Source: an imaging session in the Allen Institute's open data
# Deep in visual cortex, each kind of scene has its own active cells

About half a millimetre down in the visual cortex of one mouse, the work changes hands whenever the screen changes. A few scattered spots switch on one set of excitatory neurons and keep it on for minutes. Photographs switch on a second set. A film, although it too shows natural scenes, favours a third. A blank grey screen has cells of its own, which quieten when patterns appear. Even with nothing changing on the screen, some active cells give way to others as the mouse's eyelids narrow.

Running turns activity up, most strongly in whichever set a pattern has put on duty. The average activity of the tissue, which at rest differs about twofold between displays, gives little hint of these exchanges.

## The circuit and the experiment

Primary visual cortex receives signals from the eye by way of the thalamus. Its layer 5 is a main output stage. Pyramidal neurons there combine input from the layers above, the thalamus and other cortical areas, and send the result to the rest of the cortex, the striatum and the midbrain. Which of them are active determines much of what those structures learn about the scene.

This session, from the Allen Institute's V1 Deep Dive project, imaged six planes between 434 and 514 micrometres deep, six times a second for 59 minutes. That depth is probably layer 5. The mouse was a female of nearly seven months whose excitatory neurons made the calcium indicator GCaMP6s. She was head-fixed, had no task, and ran about 10% of the time. Many neurons appeared in more than one plane, so the 502 detected outlines amount to about 338 cells.

She saw full-screen drifting gratings, a 30-degree patch of grating on grey, sparse bright and dark spots, photographs, and a 30-second film repeated 30 times. Each kind came in two separate blocks, and there were also five minutes of plain grey. Gratings lasted two seconds, with a second of grey between them. Spots and photographs changed about three times a second.

Activity is given in two ways. One is fluorescence above baseline, after removing the glow of the surrounding axons and dendrites, called neuropil; a quiet cell reads 1–2% on this scale. The other is the rate of large calcium events, which stand five times above the noise and probably reflect bursts of spikes. All numbers come from this one session unless another source is named.

## Different scenes recruit different cells

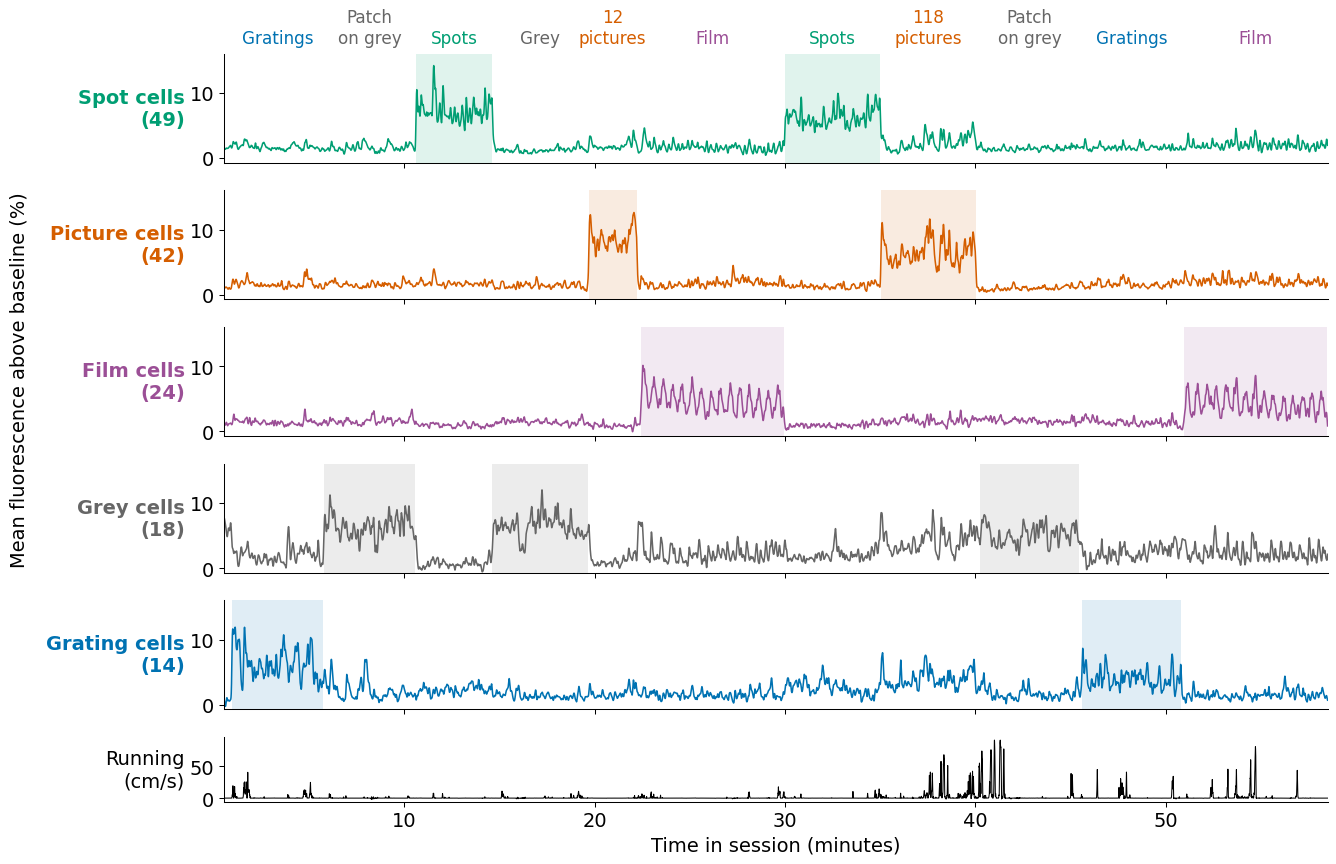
In the first block of each kind, 147 cells (43%) clearly favoured one kind of display: 49 the spots, 42 the pictures, 24 the film, 18 plain grey and 14 the gratings. The figure follows these groups through the hour, with each group's favoured blocks shaded. The second blocks, 15 to 45 minutes later, give an independent test, and 117 of the 147 cells kept their preference. For grey, the test was the later patch block, which left most of the screen blank.

The differences were large. In the second blocks, with the mouse at rest, spot cells produced 3.1 events a minute during spots and 0.3–0.7 during anything else. Picture cells produced 2.5 during pictures and 0.1–0.8 otherwise. Film cells produced 2.6 during the film and 0.1–0.4 otherwise. The grating group was the weak case: only 6 of its 14 cells kept their preference.

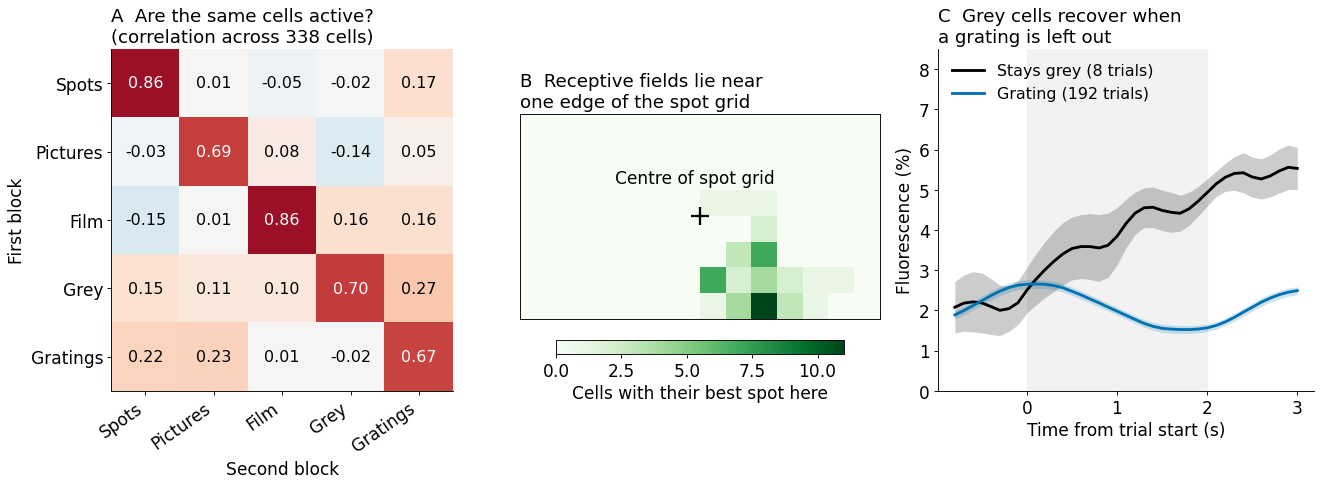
The pattern holds across all 338 cells, with no grouping (panel A). A cell's mean activity in one block predicted its activity in the other block of the same kind, with correlations of 0.67–0.86. Between different kinds, the correlation averaged only 0.07. So cells that were busy in one setting were hardly more likely than others to be busy in the next. One second of population activity identified which of the five displays was showing 87% of the time in the later blocks. Pupil size and running alone managed 18%, which is chance.

Slow drift cannot explain groups that switch at block boundaries and return later. Nor were the groups separate patches of tissue. They were intermingled, and the neuropil around them behaved almost identically.

That stimulus category can be read from mouse visual cortex is known (Esfahany and colleagues, 2018). This session shows a simple basis for it at this depth: sustained differences in which cells are active. A plausible mechanism is that each cell needs a particular combination of size, contrast and timing to cross its burst threshold, while shared inhibition holds the others down. The displays differed in all these ways at once, and film cells may simply like the contents of this one clip. The groups need not be distinct cell types, and more than half the cells fell clearly into none.

## Pictures and spots drive their cells in different ways

Picture cells were chosen during a loop of just 12 photographs, so they might simply have liked something in those 12. They did not depend on them. In the later set of 118, they averaged 5.5% for the original pictures and 5.4% for the others, against 2.0% for the film and 1.1% for grey. The slow indicator blurs one picture into the next, but activity held up even through runs of new ones.

Content still mattered to each cell. Of the 42, 34 distinguished among the 12 pictures, and a cell's favourite later drew about three times its average response to the 118. Half had some moment in the film that exceeded their average for pictures. My guess is that the slide show suits them because it supplies rich new scenes, abruptly and often. Change alone was not enough. The spots changed at the same rate and left them quiet, and the sudden onset of a full-screen grating drove them only about a quarter as much as a picture.

Spot cells had more conventional receptive fields, small regions where a stimulus excites the cell. Such fields could be mapped in 52 cells, half preferring bright spots and half dark. Their calcium signals reached half height roughly 0.2 seconds after a spot appeared. Mapped fields were found in 26 of the 49 spot cells, but in only 2 picture cells and no film cells. Spot cells thus fire for a small isolated mark, yet do little when a full-screen picture covers the same place. Suppression from the surrounding visual field is a plausible reason.

The position of the fields matters (panel B). Of the 52, 37 lay in the outermost two of the grid's eight rows, on one side. The grating patch sat near the centre and probably missed most of them. Only 15 cells (4%) showed even marginal tuning to it, against 119 (35%) for full-screen gratings, and apart from a small response the population treated the patch much like plain grey. This session therefore cannot test surround suppression directly. Some picture cells may also have fields beyond the spot grid, which would exaggerate the split between those two groups. It would not explain the split between pictures and film.

## Some output-layer cells are busiest when there is nothing to see

The 18 grey cells, 5% of the population, produced 2.0 events a minute in their test block and 0.6–1.0 under the four patterned displays. They tracked the screen from second to second (panel C). Each grating pushed them down to about 1.6%. On the eight trials when the grating was left out, they climbed from about 2.5% to 5.4% within three seconds.

Suppression reached beyond this group. Compared with grey, spots raised 79 cells and lowered 41 in both blocks, although they occupied only about 5% of the grid at a time. Full-screen gratings raised 41 and lowered 25. In the resting mouse, those grating blocks, pauses included, produced the same overall event rate as grey, 0.47 per cell per minute. A strong stimulus can therefore change which cells burst with little change in how much bursting there is.

Grey cells were brighter at baseline than cells of the other groups, and their outlines were 18% larger in area. That would fit large pyramidal neurons that fire steadily until visually driven inhibition stops them, though their identity is a guess. Their preference was also not absolute: six of the 18 were most active in the later picture block, when the mouse ran most.

Millman and colleagues (2020) found that suppression by high-contrast gratings was common in one class of inhibitory cell, the VIP neurons, and rare in excitatory cells, including those of layer 5. The fraction here is modest too. But because these cells are so active on grey, their silence could be a clear signal to their targets.

## One set of cells replaces another as the eyelids narrow

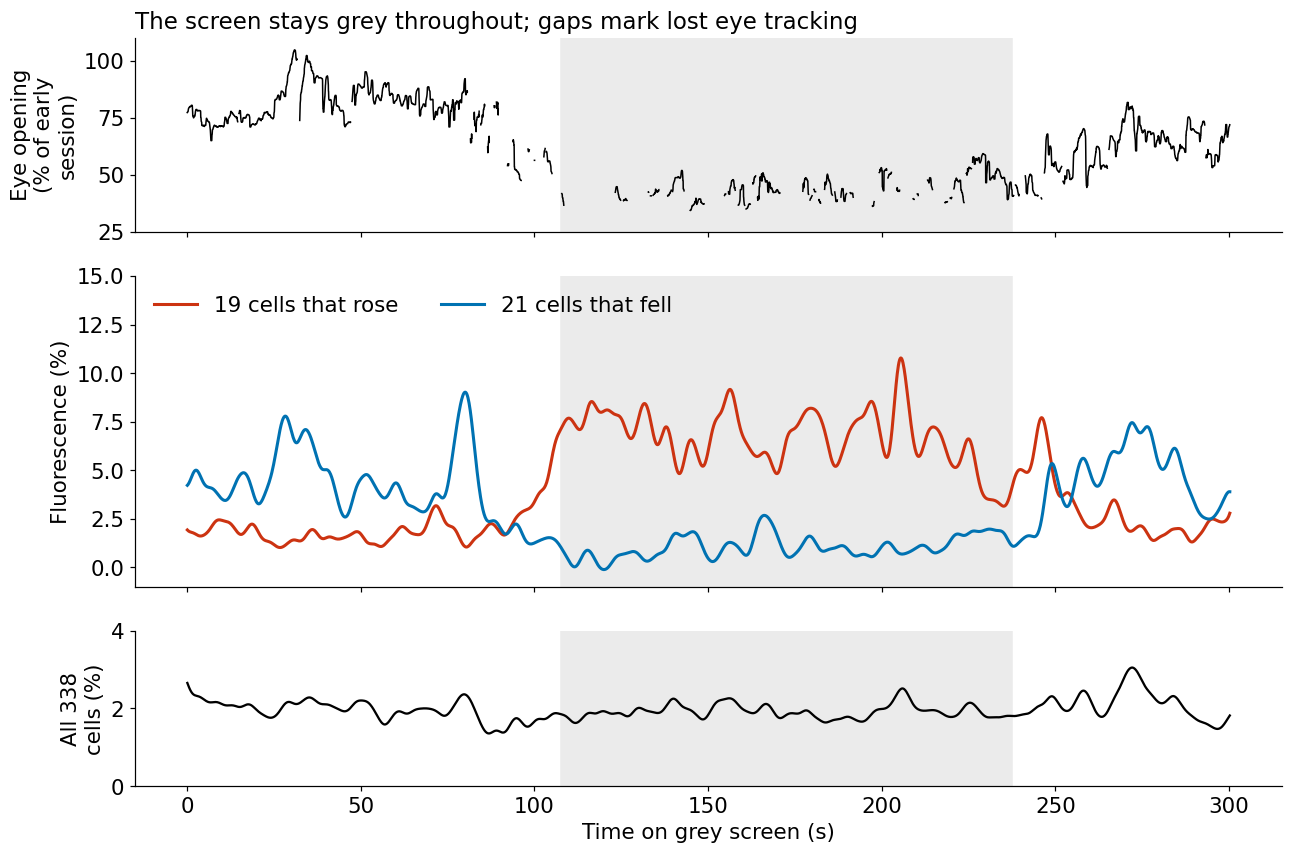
Partway through the plain grey period, the eye narrowed for a little over two minutes (shaded). Its opening fell to about 60% of the value just before and after, and the tracker lost it for more than half of that time. The visible pupil shrank by about a quarter, and the mouse was mostly still.

Mean activity barely moved, from 2.1% to 1.9%. Beneath that average, 19 cells rose from 1.9% to 6.7% and 21 fell from 4.8% to 1.0%. About a third of each set were grey cells. Both sets reverted when the eye reopened. These cells were picked from this one episode, so the sizes are flattering, but similar stretches of other blocks typically had only a quarter as many changing cells. The relation also held elsewhere. In both patch blocks, with the mouse at rest, the balance between the same two sets followed the eye's opening, with correlations of −0.68 and −0.43. A shift of focus is an unlikely cause: all 23 of these cells that were also seen in other planes changed in the same direction there.

The mouse may have been drowsy, or the lids may simply have changed the light reaching the retina. Without brain-wave recordings the two cannot be separated. One result argues against pure drowsiness cells: the set that rose was also strongly active during the later picture block, the mouse's liveliest. Either way, activity on a constant screen is not a single resting state.

## Running amplifies the cells already at work

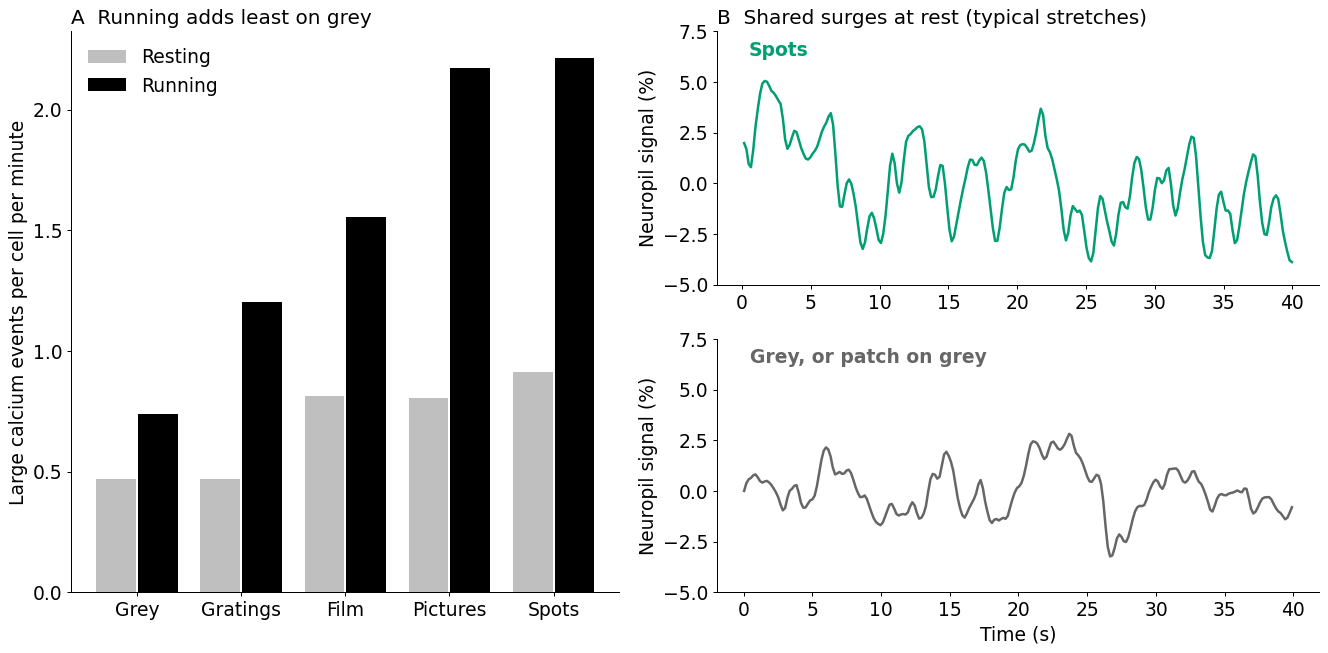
Running raised the event rate under every display, but by very different amounts (panel A). On grey, including the patch blocks, it went from 0.47 to 0.74 events per cell per minute. With gratings it went from 0.47 to 1.20, with the film from 0.81 to 1.56, and with pictures from 0.81 to 2.17. Spots gave a rise like that for pictures, though from only 19 seconds of running. Weaker arousal on grey does not account for the difference. Typical running speeds were similar, and the pupil widened by about 32% on grey against 24% with pictures.

Cell for cell, the group that suited a patterned display gained most. Its fluorescence rose by 1.6–3.5 percentage points, against 0.5–1.5 for the other groups taken together. The rise was nonetheless widespread, and that small group accounted for only 13–38% of the added activity. Grey cells gained nothing from running on grey, yet during pictures they gained almost as much as picture cells. Within the film, running lifted reliable cells from 9.8% to 13.2% at their preferred moments and only from 0.9% to 1.5% at their quiet ones.

Running, or the arousal that comes with it, therefore acts largely as a gain on visual drive. Pakan and colleagues (2016) found a related dependence in upper layers, where excitatory cells responded to locomotion during visual stimulation but largely not in darkness. Neuromodulators and a stronger thalamic signal are both plausible causes. Rapid eye movements mattered less. They occurred about five times a minute, and in the stationary mouse were followed by a mean rise of only 0.1–0.3 points.

## Flashed displays make the resting circuit surge

Even at rest the circuit was unsteady. During spots and pictures, the neuropil rose and fell in irregular surges lasting a second or a few (panel B). Their standard deviation was 1.4–1.8%, against about 1% during grey or the film.

The content of the screen explained little of this. The neuropil's time course correlated by only 0.03–0.11 between repeats of an identical picture sequence, compared with 0.29 for the film, and the positions of the spots did not predict it. The surges tracked small changes in pupil size modestly, with correlations of 0.2–0.4.

Like running, the surges carried the group on duty most. During spots, spot cells followed them with a correlation of about 0.7 and picture cells 0.2–0.4. During pictures the order reversed, with picture cells at 0.5–0.6 and spot cells at 0.2–0.5. Brain movement or stray light should not choose between intermingled cells in this way, although the active cells' own branches do contribute to the neuropil.

The visual cortex of immobile, awake mice often enters bouts of a 3–6 Hz rhythm, which visual stimulation interrupts (Senzai and colleagues, 2019). The six planes, scanned in turn, sample the neuropil fast enough to look for it. The neuropil rippled by 0.5–0.8% in step with the flashes, about as much during surges as between them, but showed no clear rhythm of its own, although the slow indicator could hide a weak one. The source of the surges is therefore unknown. My guess is that small swings in arousal have a larger effect when flashes are driving the circuit hard.

## Rare events make a stable record

The median cell produced 0.63 large events a minute, and the middle 80% of cells ranged from 0.15 to 1.7. A typical event peaked at 21% and stayed above half height for 2.2 seconds, a duration that partly reflects the slow indicator. On average 2.7% of cells were in such an event at any moment, and never more than about 14%. Events came in clusters, but no small elite monopolised them: the busiest tenth of cells supplied 29%.

The film shows how much these rare events convey. Although only 24 cells clearly favoured it overall, 269 (80%) were locked to its time course. A typical reliable cell responded for about 3 of the 30 seconds, and even at its best moment produced a large event on only 27% of repeats. Together, however, the cells identified the exact second of the film 84% of the time, using patterns from nearly half an hour earlier. Their large events alone gave about 80%. Chance is 3%.

Responses faded at two speeds. Spot and picture cells lost 15–55% of their opening activity within the first minute of a block, and held roughly steady after that. The first showing of the film drew a response 23% larger than the next fourteen, though the mouse also ran a little during it. The population as a whole then changed little, and the second film block was within a few per cent of the first. The film cells themselves, however, kept fading. Between showings 2–4 and showings 13–15 they lost about a quarter of their activity, even with the mouse at rest.

Fast processes such as synaptic depression, or the fading of surprise, could explain the early drop, and slower habituation to the repeated clip the later one. The pattern of the response survived both. Single showings resembled each other about as much across blocks (correlation 0.24) as within them (0.25), so which cells marked which moment showed almost no drift.

## What this suggests about the layer

These deep neurons carry information on two time scales. Over minutes, the identity of the active cells tells what kind of scene is present, including an empty one. Over seconds, sparse events tell what is happening within it. Running and internal surges change the strength of that message while largely preserving which cells send it.

This is one mouse and one small volume, with receptive fields near the edge of the spot grid, seen through an indicator that misses much ordinary spiking. The most useful next fact would be where the spot, picture and grey cells send their axons. If their targets differ, a change of scene would also change which parts of the brain hear from visual cortex.

